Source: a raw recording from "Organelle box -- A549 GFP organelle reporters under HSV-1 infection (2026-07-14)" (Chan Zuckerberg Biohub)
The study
Live human A549 lung adenocarcinoma cells, each well carrying one GFP-tagged organelle marker, are left uninfected or infected with mCherry-tagged herpes simplex virus 1 (HSV-1) at MOI 3 and imaged on a spinning-disk confocal.

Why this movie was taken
It is one of 32 infected fields (wells C6, D6) filmed with this marker, alongside 17 uninfected fields (A6, B6), as part of a survey of organelles during infection; it was not chosen for what it shows. Four panels show one field. Top left: GFP-tagged ATP1B3, a plasma membrane marker, as a maximum projection that may not span the whole cell depth. Top right: label-free phase, one plane. Bottom left: the virus's mCherry, which fills infected cells, one plane. Bottom right: Hoechst (DNA), one plane. Six frames, at 0, 3, 6, 9, 12 and 15 h after virus was added; 0.351 µm per pixel. Cells can move, divide or detach unseen between frames. Fluorescence is shown at fixed contrast with gamma 0.7, and the brightest parts can saturate. Bleaching, drift and focus are not corrected.

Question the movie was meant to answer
Do the ATP1B3 signal, cell shape, viral mCherry and DNA staining change over 15 h after HSV-1 is added, and if so when and in which cells?

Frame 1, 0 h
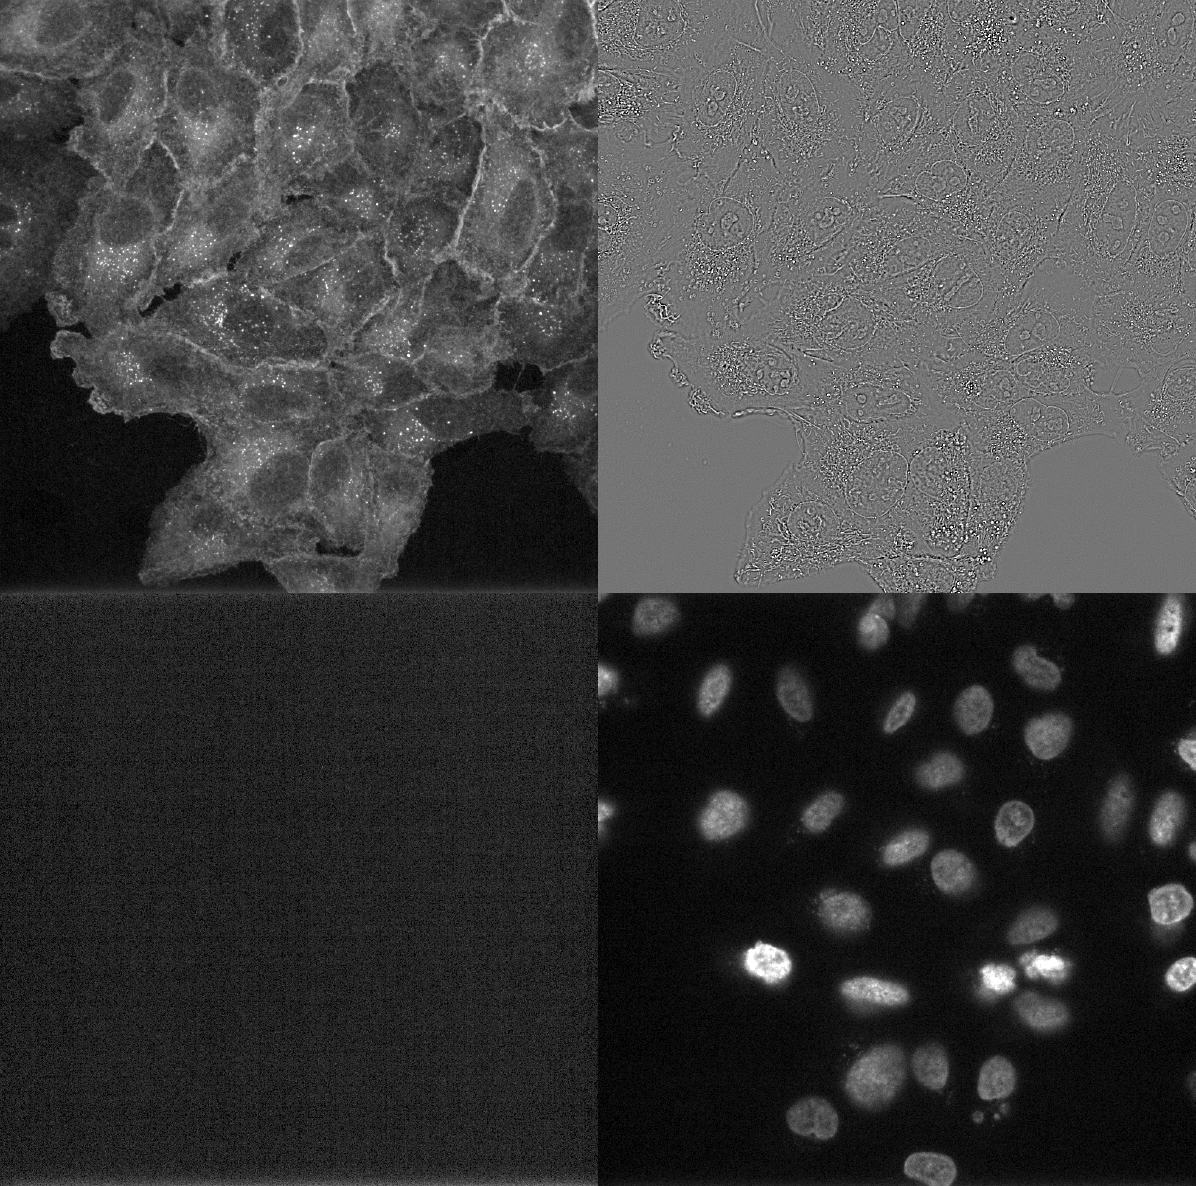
These A549 cells form an epithelial-like sheet with free edges, and none yet shows signs of infection. ATP1B3 is the β3 subunit of the Na,K-ATPase, the pump that exports sodium and imports potassium. From other work, β subunits help the catalytic α subunit fold, leave the ER and reach the surface. Here ATP1B3 outlines cell contacts, where two membranes meet edge-on, and covers the cell surfaces. It also marks puncta clustered beside nuclei, probably endosomes, lysosomes or Golgi-derived carriers. Border cells extend ruffled, ATP1B3-rich lamellipodia into open space, so their actin-driven edges are active.

HSV-1 is known to fuse with cell membranes, send its capsid to a nuclear pore and release its DNA into the nucleus. There it expresses genes in a cascade and builds replication compartments that push host chromatin aside. At MOI 3, about 95% of cells should receive virus if the titre holds for A549. The experiment asks how the surface, cell shape and chromatin respond.

No cell has mCherry above background, as expected before viral gene expression. Most nuclei are smooth ovals, with nucleoli visible in phase. A few have brighter, clumpy DNA, including a close pair that could be recent daughters or stressed cells; this predates any viral effect.

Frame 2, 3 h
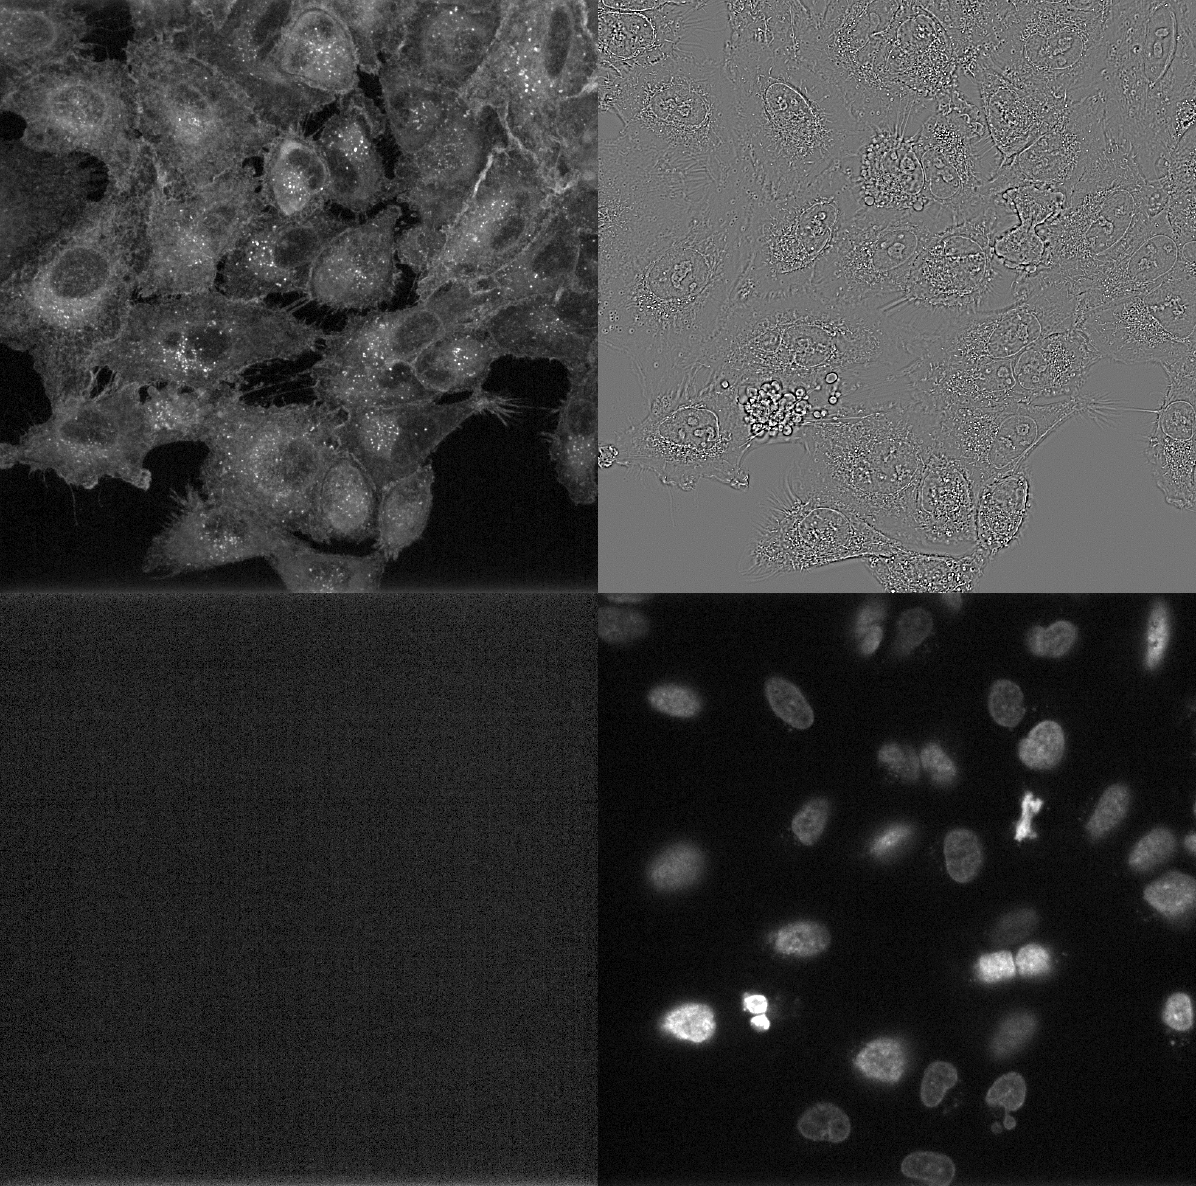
The epithelial-like sheet is loosening before any viral mCherry is detectable. Many neighbours have pulled apart, leaving gaps bridged by thin ATP1B3-positive strands, probably retraction fibres still anchored by adhesions. Total cover has barely changed, but the uninfected fields spread and narrow their gaps over the same 3 h, so failing to spread is itself a difference. Some border cells now have spiky margins instead of broad ruffles. An early viral cause is plausible: HSV-1's incoming vhs nuclease is known to degrade host mRNA at about a quarter per hour by 2 h (PMC7925104). Handling is not excluded.

Many bright ATP1B3 contact lines have faded, though some persist. Signal per covered area is down about 18%, against 8–10% in three uninfected fields, which also lose bright contact lines. Fading lines alone are therefore not a viral sign. Membrane signal and perinuclear puncta remain.

At least one cell has died, probably by apoptosis: its DNA forms two dense balls and its body has broken into vesicles. Another has a beaded, hourglass-shaped outline around an elongated mass of condensed DNA that spans the waist. It may be a faulty division with DNA caught in the furrow, or a dying cell. The earlier bright, clumpy pair is now two smoother, abutting nuclei, favouring daughters over dying cells. Most other nuclei remain oval, with no clear chromatin displacement.

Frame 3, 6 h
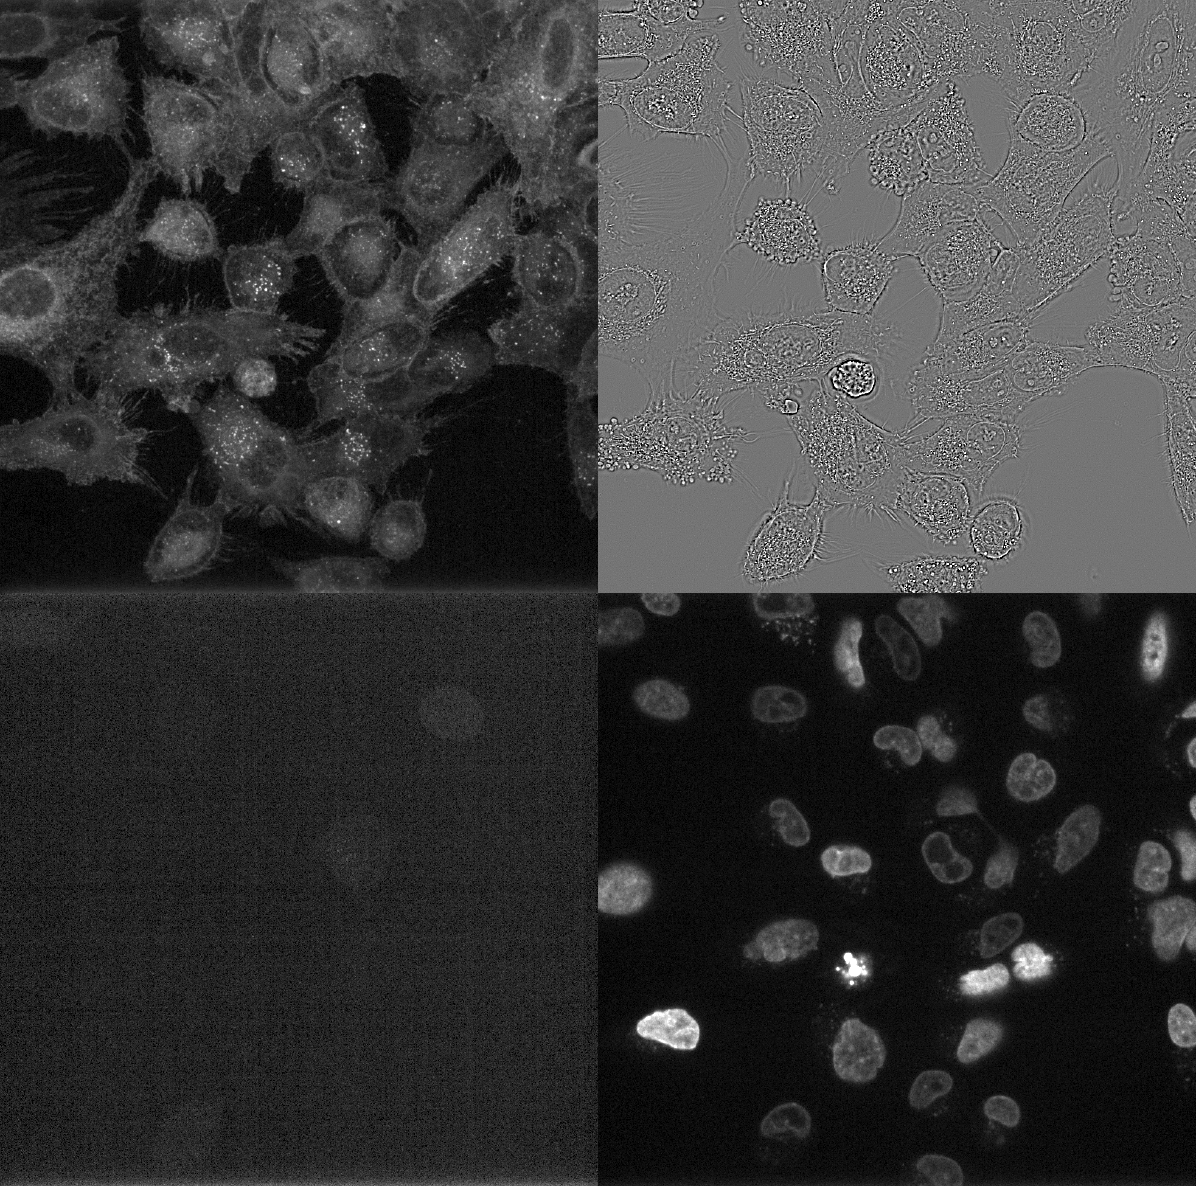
HSV-1 gene expression has now become detectable: faint mCherry fills about four cells, including a rounded one and one whose nucleus has two large DNA-poor areas. Similar clearings with DNA pressed to the rim appear in about a quarter of nuclei, some in cells without clear mCherry, and many nuclei are indented or bean-shaped. Such clearings are rare in uninfected fields. These areas are probably growing viral replication compartments displacing host chromatin, though enlarged nucleoli could contribute; mCherry may simply lag behind or lie below detection.

The sheet keeps coming apart as more cells shrink or round up, leaving retraction fibres across wider gaps, while uninfected cells keep closing theirs. Most continuous ATP1B3 contact lines have gone. ATP1B3 still marks surfaces and puncta, but its signal per covered area is down by about a third since 0 h, against 12–20% in uninfected fields. So dimming beyond bleaching has begun while almost no cell shows mCherry. Early host shutoff could cut pump supply, and cells that no longer overlap would also look dimmer.

Hoechst specks beside nuclei have become much more numerous. Uninfected cells gather them too, more slowly, so dye in lysosomes is likely, with cytoplasmic DNA possible. The fragmented DNA in one small, compact cell is either the earlier corpse displaced or a new apoptosis. Two nuclei joined by a thin DNA strand now lie near where the hourglass-shaped cell was, so it probably divided with a chromatin bridge.

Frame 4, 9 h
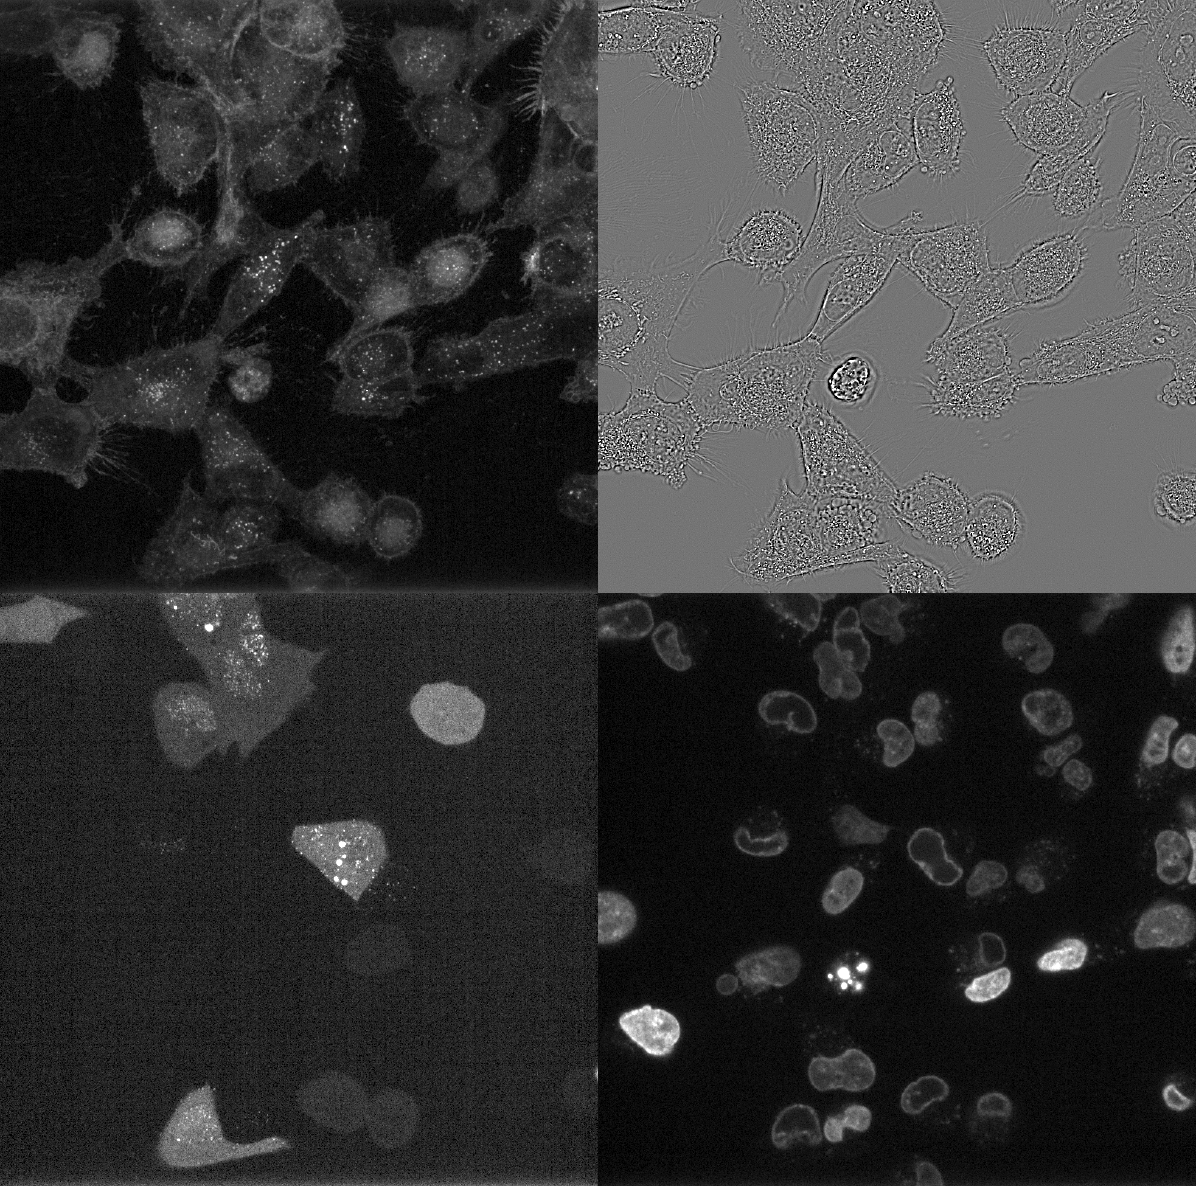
HSV-1 has moved into strong gene expression in a subset of cells. The rounded cell and its neighbour with two DNA-poor nuclear areas, both faintly mCherry-positive at 6 h, are now bright, as are cells along the borders and in a packed cluster. That neighbour's nucleus is now one hollow, peanut-shaped space with DNA pressed to its rim, so its replication compartments have probably merged. About 40% of nuclei now show clearing, some with little mCherry, so reporter level remains an imperfect measure of viral progress. Bright mCherry puncta in several cells overlie nuclei; they could be nuclear assemblies or aggregates, or vesicles above or below. The cluster's continuous mCherry could mean fused cells or simply overlap.

Gaps have widened as cells round up or stretch into narrow shapes; cells cover about half the field, down from over 80% at the start. ATP1B3 signal per covered area has halved since 0 h while puncta persist. Uninfected fields lose only 13–27% by now, so bleaching cannot account for most of it; viral host shutoff, altered trafficking or loss of overlapping membranes could. The fragmented cell remains in place with its DNA in discrete dense balls, supporting apoptosis.

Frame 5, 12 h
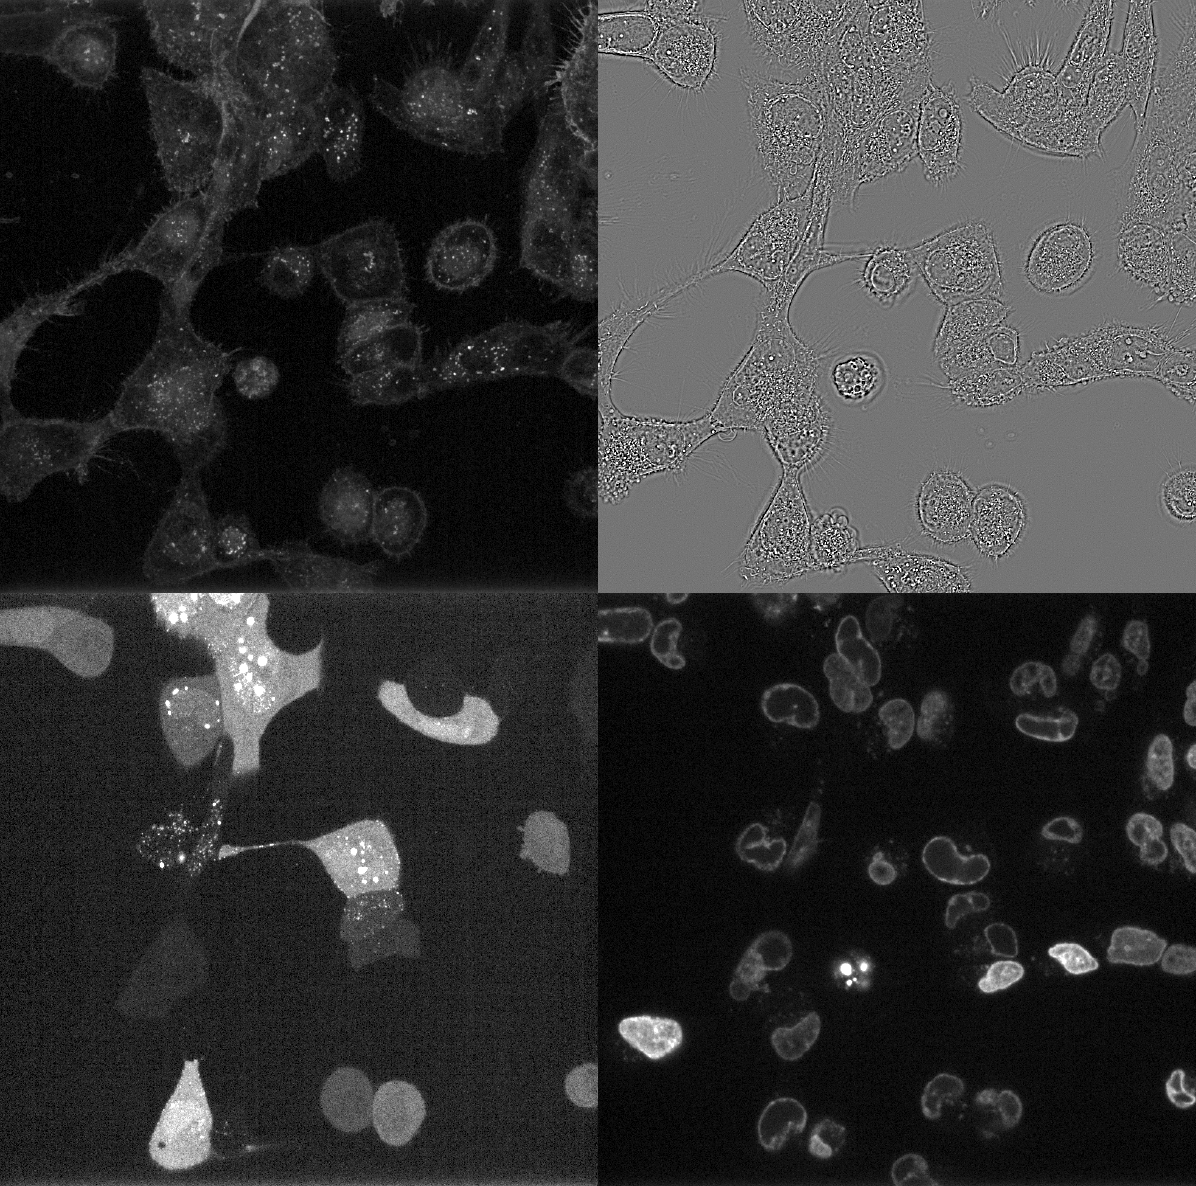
HSV-1 gene expression is spreading to more cells and intensifying in those already positive; over half of the nuclei now lie in mCherry-positive areas. Beside the peanut-shaped nucleus, one cell has newly filled with mCherry and another, barely positive at 9 h, has brightened. A barely positive cell in the right-hand group and the lower rounded pair have also strengthened. Sharp steps between neighbours around the peanut-shaped nucleus argue against fusion there, though the packed cluster stays ambiguous. Beside that cluster, fine puncta have given way to fewer, larger ones along the nuclear rim, probably by coalescence at or near the nuclear edge. Inside the cluster, large puncta have likewise replaced many fine ones over the nuclei.

The strongly positive cell that was rounded at 6–9 h has probably become a crescent wrapped around a neighbour that is only weakly positive, so rounding is not always final. Hollow, rim-stained nuclei are now common, at over half, including in an isolated round cell without clear mCherry, so viral takeover probably outpaces the reporter. Another hollow-nucleus cell has mCherry puncta but almost no diffuse signal, perhaps from internalised material.

Cells are separating into rounded individuals and taut strands around wide gaps. ATP1B3 still rims the rounded cells, so their membranes retain the subunit. One small cell is blebbing and has clumped DNA, so it may be dying.

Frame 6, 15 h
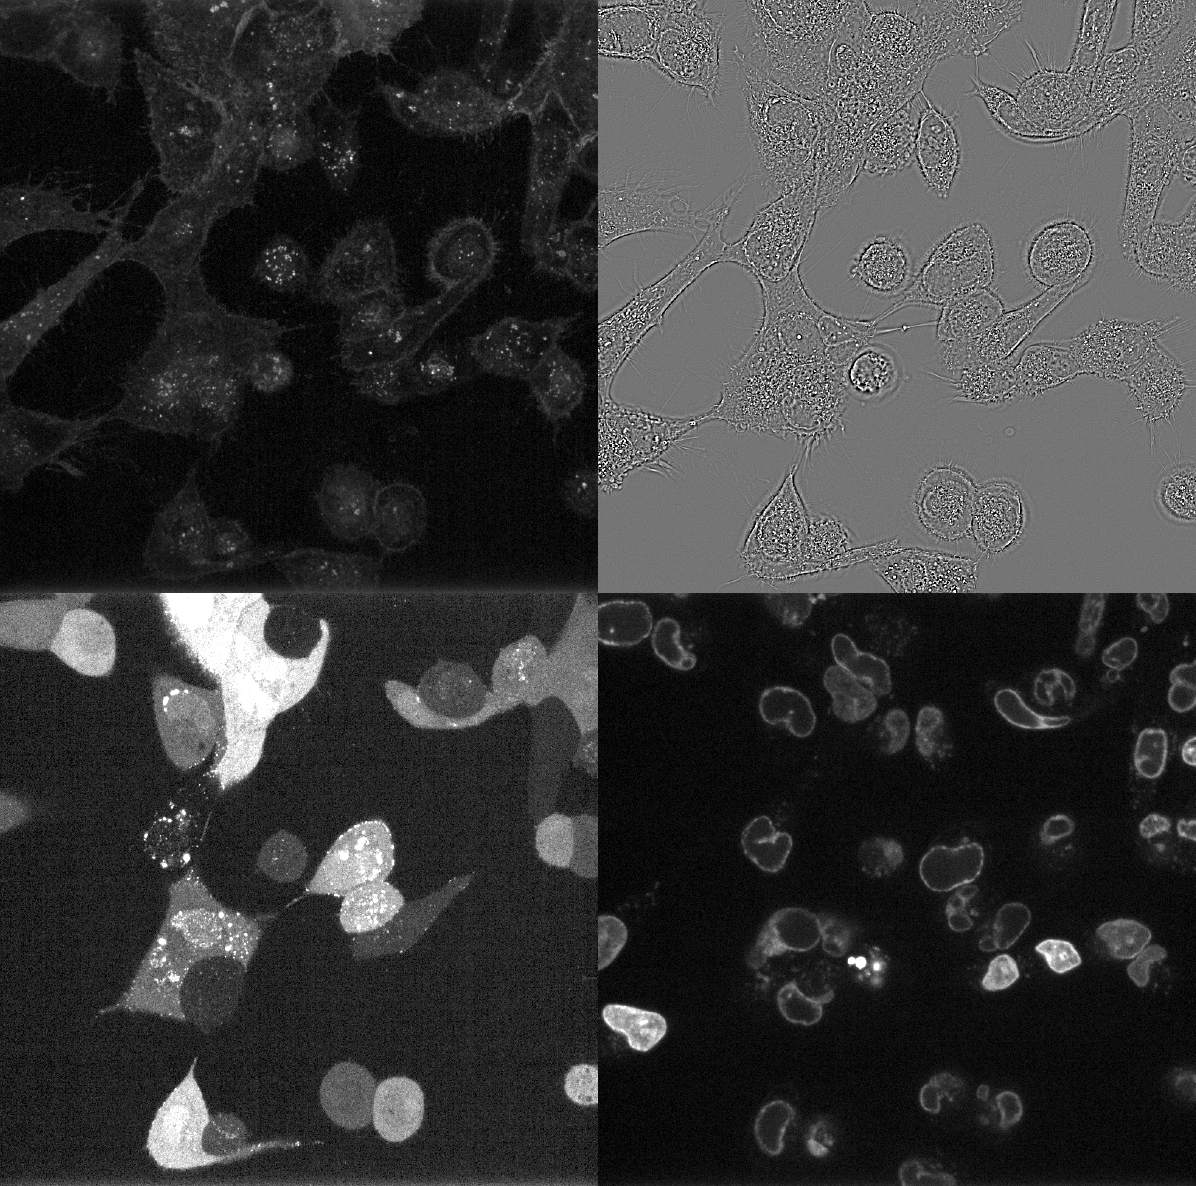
HSV-1 gene expression has now reached most cells in this field, about 70% of nuclei, and late starters are catching up. The packed cluster saturates mCherry, the lower neighbour of the peanut-shaped nucleus has become bright, and several right-hand cells have newly turned on. The large, previously faint cell now has diffuse mCherry plus many puncta: fine ones over its hollow nucleus and coarse ones outside it, so puncta are not exclusively nuclear assemblies.

The isolated round cell still has a hollow nucleus without clear mCherry, and the puncta-only cell still lacks diffuse signal. Three bright, DNA-filled nuclei and the apoptotic cell also lack clear mCherry; the former may be uninfected or delayed.

Cells continue retracting or stretching, and one crescent cell's nucleus has become a thin, tailed shape around its round neighbour, which has itself turned more strongly positive. Uninfected cells have meanwhile grown to nearly full cover. ATP1B3 persists at rims and puncta, but signal per covered area is about a third of its 0 h level, against losses of 15–30% in uninfected fields. It is similarly low in mCherry-positive and mCherry-negative areas, so the loss does not follow the reporter. The small cell that was blebbing now looks smoother and is weakly mCherry-positive, so it was probably still able to express viral genes.

